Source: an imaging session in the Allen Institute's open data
# The picture sets the level: VIP interneurons in the visual cortex of a running mouse

VIP interneurons are best known as the cells that tell visual cortex the animal is moving. In this mouse, which ran almost without rest, they followed the picture on the screen more closely than they followed the running. Each of eight photographs, flashed over and over, held the local VIP population at its own level, and the highest level was about seven times the lowest. A mouse standing still before a favourable picture had more VIP activity than the same mouse running before an unfavourable one. Yet the pictures as a whole gave less activity than a blank screen, and on the blank screen, chiefly late in the session, some of these cells did something unexpected: they became active when the mouse briefly stopped.

## The cells and the experiment

VIP cells, named for the vasoactive intestinal peptide they contain, are inhibitory neurons whose main targets are other inhibitory neurons, the somatostatin cells. Somatostatin cells inhibit pyramidal cells and also inhibit VIP cells in return. When VIP cells gain the upper hand, pyramidal cells are thought to be released from inhibition. Other work shows that running recruits VIP cells, probably in part through acetylcholine (Fu et al., 2014, Cell), and that high-contrast gratings suppress them (Millman et al., 2020, eLife). The scheme is incomplete, since during visual stimulation running recruits somatostatin cells too (Pakan et al., 2016, eLife).

Here 25 VIP cells, three of them too faint to show a clear cell body, were imaged with the calcium indicator GCaMP6f, 175 µm deep in primary visual cortex, in a six-month-old male mouse. The mouse had been trained to report picture changes, but on this day it only watched and got no reward. It had met these eight pictures in just one earlier session. For an hour, a picture appeared for 250 ms every 750 ms, with grey in between. It repeated for a series of about nine seconds and then another took over. There were 359 changes, and 203 flashes were left out. Five minutes of blank grey came before and after, and a short film ended the session. The mouse ran for 86% of the picture hour, at a median speed of 37 cm/s, and covered 1.4 km in the whole session.

Activity is given as the percentage by which fluorescence exceeded a cell's resting level, and differences as percentage points. The resting level includes a large background, so the percentages understate the real changes, and ratios between them are approximate. A little screen light reached the detector, which confirmed stimulus timing to within one imaging frame. Fluctuations in that light and in the glow of the surrounding tissue have been subtracted.

## Each picture holds the population at its own level

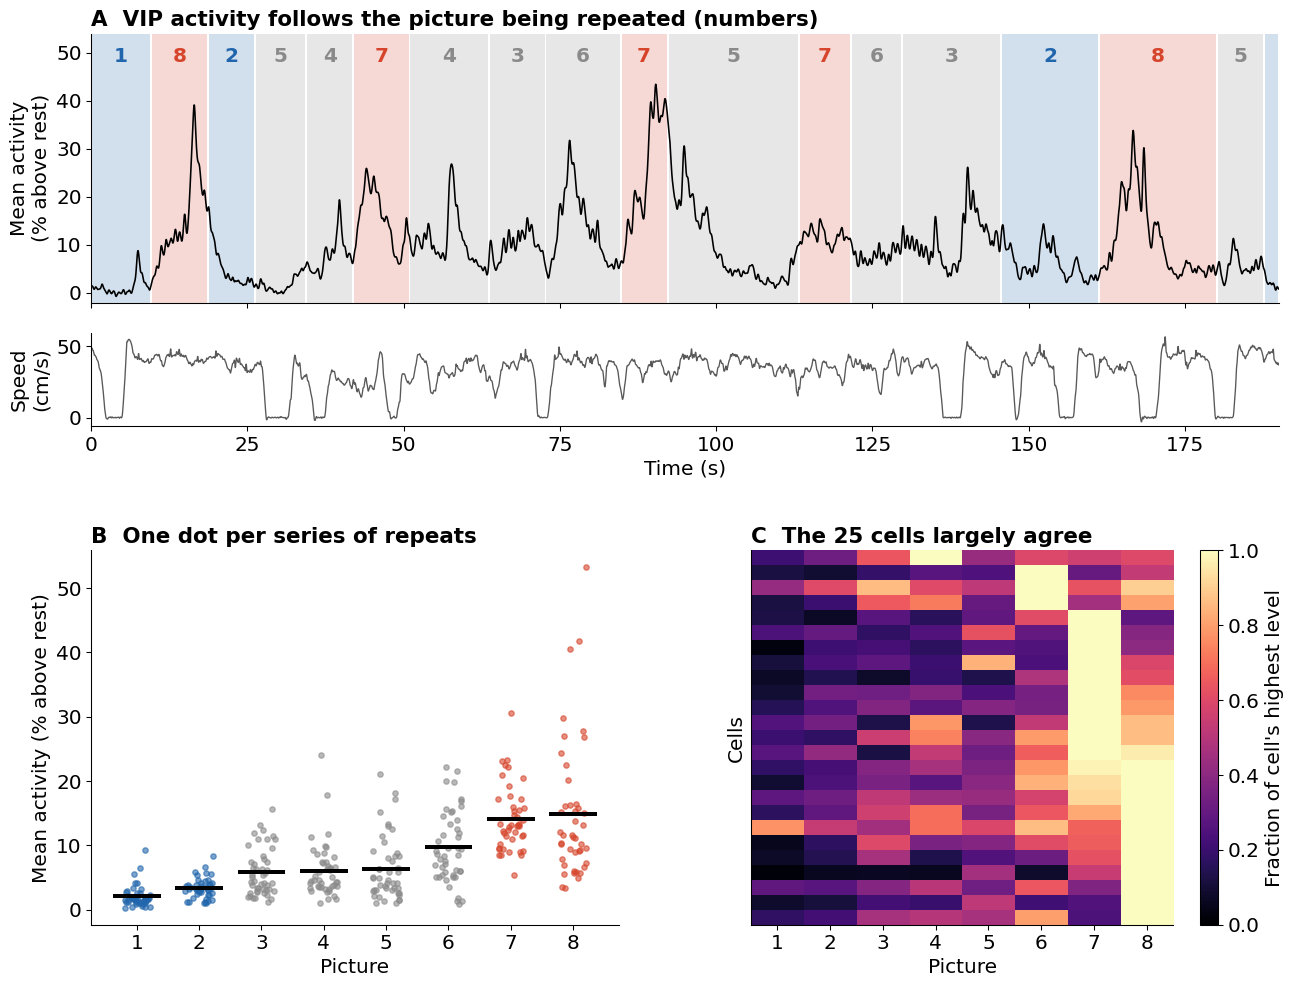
The pictures are numbered here from least to most effective. Once a series had settled, the population sat at 2.1% under picture 1 and 3.3% under picture 2, the "low" pictures. It sat at 14.2% and 14.9% under pictures 7 and 8, the "high" ones (panels A and B). Picture identity accounted for 40% of the variation among the 360 series, against 2% with shuffled labels. Individual flashes added only a ripple of one or two points, and the differences between pictures were still at full size at the end of each grey gap.

The cells largely agreed with each other (panel C). Of the 25, 21 were most active under a high picture, and 21 were least active under a low one. They kept some individuality, however. From the last quarter-second of a single grey gap, the pattern across cells identified the picture in 63% of held-out cases, where chance is 12.5%. The population average alone managed 27%.

Behaviour does not explain the levels. With the mouse running at 30 to 45 cm/s and its pupil near its usual size, pictures 1 and 8 still gave about 2% and 16%. The levels were similar in the two halves of the hour (correlation 0.86).

The likely cause is the patch of each picture that falls on this piece of cortex. A patch that strongly drives the local somatostatin cells would hold all nearby VIP cells down together. In keeping with a local cause, cells that lay further apart had less similar preferences (rank correlation with distance −0.33). This remains a guess, because neither the somatostatin cells nor the content of the pictures could be examined.

## The level falls quickly and builds slowly

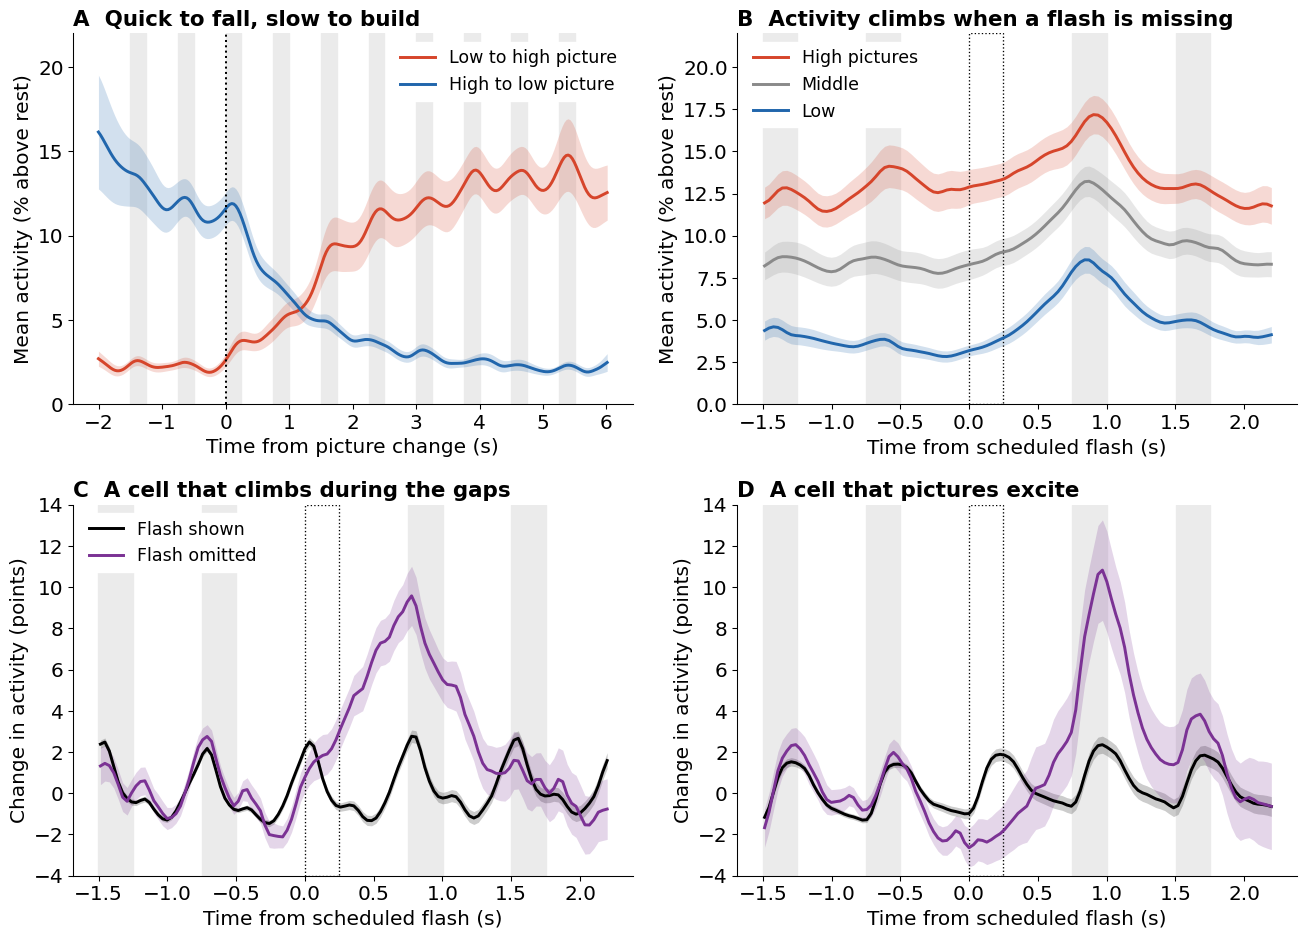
When a low picture replaced a high one, the population dropped halfway to its new level in 0.8 s (95% interval 0.7 to 1.0). The reverse took 1.5 s (1.2 to 2.4), and activity kept growing until about the sixth flash (panel A; grey bars mark flashes, and bands show standard errors). VIP activity thus built up as a favourable picture repeated, where sensory responses usually fade with repetition.

A change as such excited the cells very little. The first flash of a new picture added half a point more than a repeat did. By the second flash, activity averaged over all kinds of change was 14% below its earlier value, and it was lower in 22 of the 25 cells. Running speed barely moved, from 31 to 30 cm/s.

One possible mechanism is that a fresh picture recruits strong inhibition onto VIP cells, which wears off as the pathway carrying that picture adapts. Another is that the cells simply recover slowly from the preceding picture. The indicator may exaggerate the asymmetry, since it responds disproportionately to sustained firing. Its slow decay also helps to carry the level across the gaps, so the level should not be read as a memory of the picture.

## The cells are most active when pictures stay away

The blank screen gave more activity than the average picture. The population averaged 13.6% during the opening blank period, or about 10% before a surge in its last minute, and 6.8% in the next ten minutes of pictures. It averaged 8.5% in the last ten minutes of pictures and 23.5% in the closing blank, when 24 of 25 cells increased their activity. The mouse ran less in those last ten minutes, but the gap remained when only running was counted (9.6% against 22.6%). The net effect of the flashes was thus to suppress. The high pictures roughly matched the opening blank and fell short of the closing one, so they may mainly be those that suppress least.

A single missing flash gave a small version of the same effect (panel B of the figure above). The population climbed smoothly from 7.9% to 13.4% and turned down about 0.1 s after the next picture arrived. Sixteen cells took part, and five of them supplied nearly two thirds of the rise. Measured just before the next flash, the rise averaged about 3 points, and it was not reliably different under low and high pictures. The cells may simply be recovering from the inhibition left by the last flash. Recordings of spikes in this task likewise show visual cortical neurons ramping straight through the moment of the missing picture (Nitzan and Buzsáki, 2025, Science Advances). No prediction of the flash is needed to explain the climb, although none is ruled out.

Suppression is not the whole story. Some cells climbed in every gap and were cut off by the next flash (panel C), while others were driven by the flash, especially after an omission (panel D). Seventeen cells rose after the onset of at least one picture, twelve fell after at least one, and seven did both, depending on the picture. Under their preferred picture, 15 cells were more active than in the opening blank, and eight were more active than in the closing one.

This mixture suits the stage of learning. Garrett et al. (2020, eLife) found that novel pictures drive VIP cells, whereas familiar ones suppress them and bring out the ramp during omissions. On only their second day with these pictures, the cells here already leaned towards the familiar pattern. The omission rise also grew across the thirds of the hour, from 1.5 to 3.5 to 4.4 points. Growing familiarity is one explanation, but the pupil widened by about 17% over the same time and the focus drifted. Cells that were fading from view also showed the early growth, from 2.2 to 4.1 points, before slipping back to 3.0.

## Running lifts most cells, but speed matters little

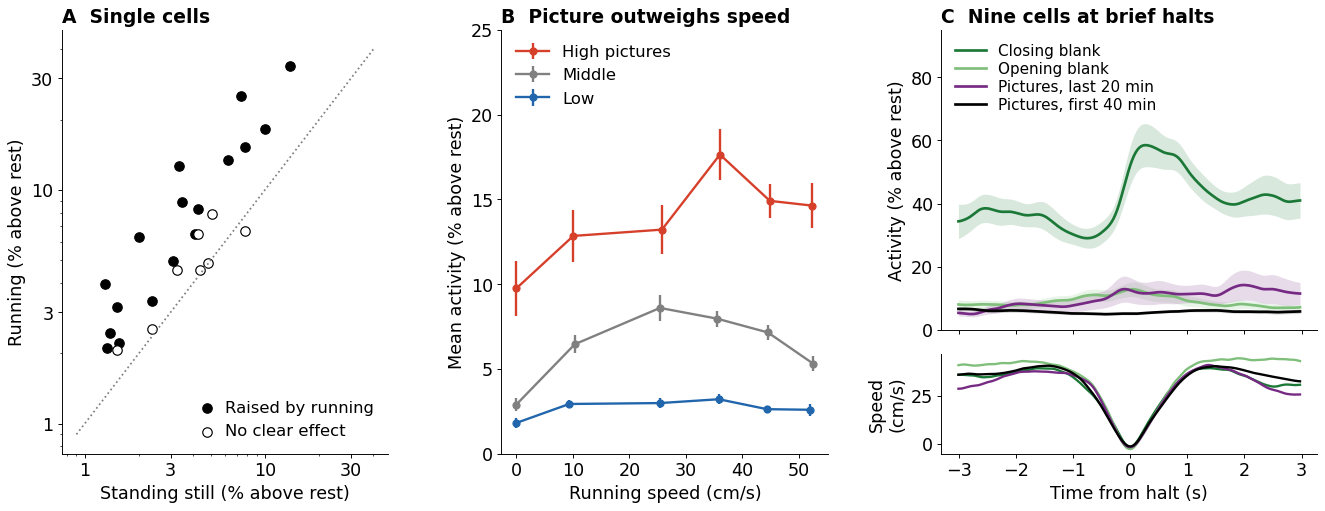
With the picture held equal, running raised the population from 4.6% to 8.3%. Seventeen cells were significantly raised and none was significantly lowered (panel A). The median cell was 1.5 times as active during running, and individual cells ranged from 0.9 to nearly 4 times. Most of the gain came with the step from standing to moving. The fastest running added nothing, and under the middle pictures activity fell back at top speed (panel B).

The picture set the range within which running worked. Under low pictures, running moved the population from 1.6% to 2.8%. Under high pictures it moved it from about 10% to 15.5%. On held-out data, the sequence of pictures predicted 28% of the flash-to-flash variation in population activity, while speed and pupil together predicted 5%. This comparison owes something to a mouse that seldom rested, and usually for only a few seconds. Pakan and colleagues found a four- to fivefold difference between running and rest, and a drowsier animal might have shown that here.

The cells that running raised most were largely those that climbed most during omissions (rank correlation 0.6). A simple reading is that movement supplies a steady excitation to these cells and that each picture interrupts it. In keeping with this, the omission rise was only 1.6 points on the 18 occasions when the mouse was stationary, mostly late in the hour, against 4.5 points during running at the same stage. On these few occasions, running seemed to enlarge the rise without being required for it.

## On a blank screen, some cells mark a brief halt

This mouse often braked from full speed, paused for well under a second and ran on. During the pictures, 161 such halts lowered the population by about 1 point, as expected of cells that follow running. On the blank screen, 47 halts raised it by about 3 points. The nine most responsive cells gained about 10 points on the blank screen and almost nothing on average during pictures (panel C of the figure above). They became active as the mouse came to rest, before it was back at speed. In the 14 blank-screen pauses that lasted over a second, they usually rose at the stop and again at the restart.

The effect belonged mainly to the closing blank, where halts raised the population by 7 points. In the opening blank the population did not change, although the five cells that responded best there responded again an hour later. Time in the session mattered as well as the screen, perhaps because the pupil had widened and several of the nine cells had drifted into better focus. They gained nothing at halts in the first 40 minutes of pictures, about 4 points in the last 20 minutes, owing to a few large responses, and about 20 points in the closing blank. Movement of the brain is an unlikely cause, because the tissue shifted sideways by the same amount, less than a micrometre, at halts with and without pictures.

These cells may respond to a change of movement, or to the small jolt of arousal that comes with it, through an input that visual suppression usually masks. Halts also brought eye movements and occasional blinks, so a visual trigger cannot be excluded. In either case, these cells did not simply follow running speed.

## Long single events and rare collective bursts

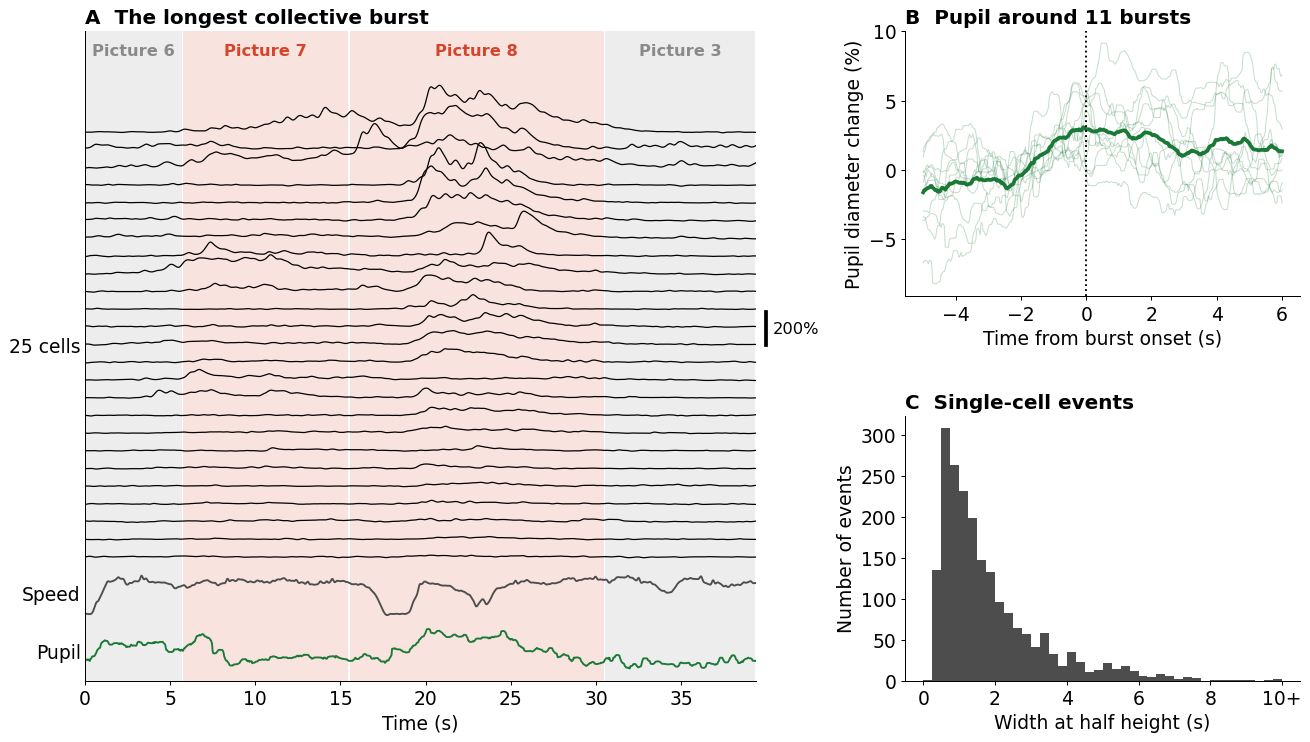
Large events, meaning distinct peaks more than 30% above rest, were sparse and unevenly shared. There were 2,077 in the picture hour. The median cell produced 0.8 per minute and the busiest 6.2, and five cells produced 56% of the total, partly because events are easier to see in bright cells. The median event reached 63% and was 1.4 s wide at half height, and 17% lasted more than 3 s (panel C). Among the more active cells, typical widths ranged from 0.8 to 3.5 s. The fastest events fell by half in about 0.3 s, so the long ones probably reflect seconds of sustained firing.

Eleven times in the hour, more than half of the cells were simultaneously in the top 3% of their own range (panel A). These bursts lasted 0.4 to 6.6 s and involved up to 20 cells. With the cells' records shifted in time against each other, no more than eight ever coincided. A shared liking for the same pictures was not enough to produce bursts either. Even after the effects of pictures, speed and pupil were removed, virtually every pair of cells remained positively correlated, with a median of 0.26.

The bursts tended to come with both arousal and a permissive picture. The pupil widened around ten of the eleven, by about 3% in diameter on average, beginning about two seconds ahead (panel B), though most widenings of that size passed without a burst. Five came within about three seconds of a fresh start of running, where about two would be expected by chance. Ten fell under the three most effective pictures, which filled 37% of the time. The remaining one came at an omission, and none occurred under a low picture. Once the pictures ended, bursts were no longer rare: about ten came in the five minutes of the closing blank, against one in the opening blank. A plausible mechanism is that a pulse of neuromodulator tips the contest with the somatostatin cells, but only when visual inhibition is already weak. VIP cells would then silence their rivals and free each other further.

## No cell was entirely indifferent

All 25 cells distinguished the pictures better than shuffled labels allowed, and 24 followed the rhythm of the flashes. Three came close to responding to nothing, with picture identity explaining only 5 to 7% of their variation, compared with 55% in the best cell. Two of the three produced just one large event each, both in the first half-minute of the pictures.

These three should not be taken for a silent subtype, because all were fading from view and one was barely visible to begin with. Over the hour, 15 cells lost more than half of their resting brightness while seven grew brighter, the signature of a slowly shifting focal plane. The fading cells and the rest ranked the pictures alike (correlation 0.84), so the drift did not create the main result. It does make any cell's apparent silence weak evidence. The population was also low during the closing film, at 7.5%, or about 10% while the mouse ran, and 18 cells repeated their time course across its ten showings. They did so weakly, and the mouse's running partly repeated too.

## What this suggests about the circuit

In this one patch of cortex in one mouse, VIP activity behaved like a drive linked to movement and arousal, held in check by the visual scene. The check differed greatly between pictures, was shared by neighbouring cells, took hold within a second and eased when the screen stayed empty. If VIP cells disinhibit pyramidal cells here, the boost that running gives to vision would not be uniform. It would be greatest wherever the scene leaves the local VIP cells free, and it would shift from place to place as the scene changes. That is a prediction, since the pyramidal and somatostatin cells that could confirm it were not recorded.

